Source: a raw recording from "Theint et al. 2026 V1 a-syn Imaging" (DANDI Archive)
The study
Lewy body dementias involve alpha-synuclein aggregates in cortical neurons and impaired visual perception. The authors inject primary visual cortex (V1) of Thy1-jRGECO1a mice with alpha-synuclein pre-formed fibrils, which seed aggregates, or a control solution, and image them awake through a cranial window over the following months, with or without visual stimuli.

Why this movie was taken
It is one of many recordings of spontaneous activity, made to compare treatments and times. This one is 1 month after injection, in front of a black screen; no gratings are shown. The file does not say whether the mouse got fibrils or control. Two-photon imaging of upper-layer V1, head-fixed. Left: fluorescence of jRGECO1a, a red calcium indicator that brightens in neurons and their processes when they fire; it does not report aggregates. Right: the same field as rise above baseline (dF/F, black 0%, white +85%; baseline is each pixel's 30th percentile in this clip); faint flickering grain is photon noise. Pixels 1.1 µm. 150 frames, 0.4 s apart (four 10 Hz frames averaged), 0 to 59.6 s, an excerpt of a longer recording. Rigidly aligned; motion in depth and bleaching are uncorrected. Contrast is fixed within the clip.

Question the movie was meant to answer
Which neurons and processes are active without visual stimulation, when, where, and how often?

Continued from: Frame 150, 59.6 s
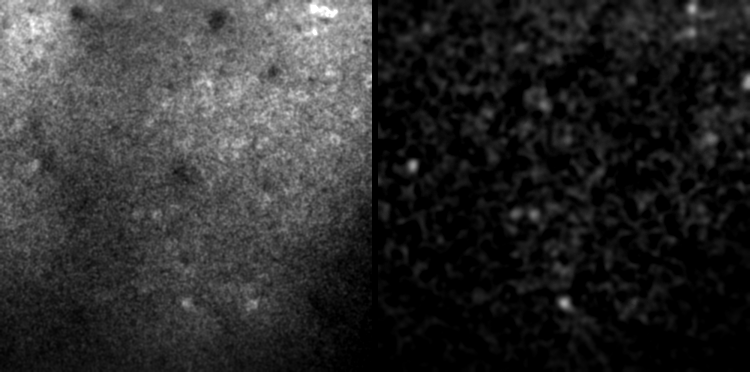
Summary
Upper-layer V1 excitatory neurons kept firing in front of a black screen, probably driven by recurrent, thalamic and arousal inputs. Spikes admit calcium, jRGECO1a reports it, and pumps clear it. In Thy1-jRGECO1a mice the signal halves in about 110 to 180 ms [PMC6181368], so rises lasting several frames imply continued firing. The usual state was sparse turn-taking, as when a left-edge soma burst at 29.6 s, separated by near-silent spells (20.4, 36.4 s).

Broader co-activations interrupted this. Three upper-right neurons and a lower cell rose strongly by 13.6 s, and the same four fired again, with others, between 20.8 and 21.6 s. Members stopped at different times, which suggests a shared trigger but cell-specific drive. A smaller event joined four right-side neurons at 24.8 s. A third broad one, with different members, built up from 57.6 to 58.8 s; a probable plane shift hid it at 59.2 s, and some members reappeared at 59.6 s. Neuropil rose and fell with the first two events while the resting somata gave no sign that a depth shift caused their ends. Several later drops (41.2, 47.2, 50.0 to 50.4 s) came with changes of plane.

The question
The movie answers partly. It clearly shows that scattered somata across V1 are active without gratings: upper right and lower centre at 13.6 s, right side at 24.8 s, left edge at 29.6 s, and left, right-edge and lower-centre cells at 59.6 s. Most turns last under about 1.5 s. Many cells appear once or a few times. The most recurrent is a mid-right soma with bouts at 2.4, 8.8, 10.4, 13.2, 15.2, 20.8 and 22.4 s and again at 55.2 s; a second mid-right soma bursts at 20.0, 24.8, 28.8, 39.2 and 49.6 s. The lower ringed soma cannot be counted, because its brightness mostly follows the focal plane.

Processes are answered poorly: faint streaks suggest active dendrites or axons, the best being one beside the lower cell at 13.2 to 13.6 s that returned at 20.8 to 21.2 s. Exact rates are unavailable because spikes merge, dim regions hide weak events and the plane moves. Treatment effects cannot be judged.

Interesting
1. The same four neurons, spread over almost 300 µm, fired in both of the first two events, about 7 s apart, and not together otherwise. This suggests a recurring ensemble; spontaneous ensembles of layer 2/3 neurons are known in V1 of awake mice [PMC8376248]. Confidence is moderate for the recurrence but low for its cause, since the plane later moved and could have hidden these cells. Longer volumetric recordings with shuffled-time controls would test it.

2. One upper-right neuron outlasted its companions in both of these events (to 14.8 s and beyond, and 22.0 s). Its position matches, so it is almost certainly one cell. Stronger recurrent excitation or weaker inhibition could prolong its firing; targeted patch recording would test this.

3. Each broad co-activation ended with an abrupt neuropil drop (14.8, 22.0, 59.2 s). The first two probably mark shared activity ending; the third probably includes movement. Arousal or running could still have triggered the events, although in darkness fewer excitatory V1 neurons respond to locomotion (28% against 47% with gratings) [PMC5030095]. Recording running, pupil size and a calcium-independent reference fluorophore would separate these causes.

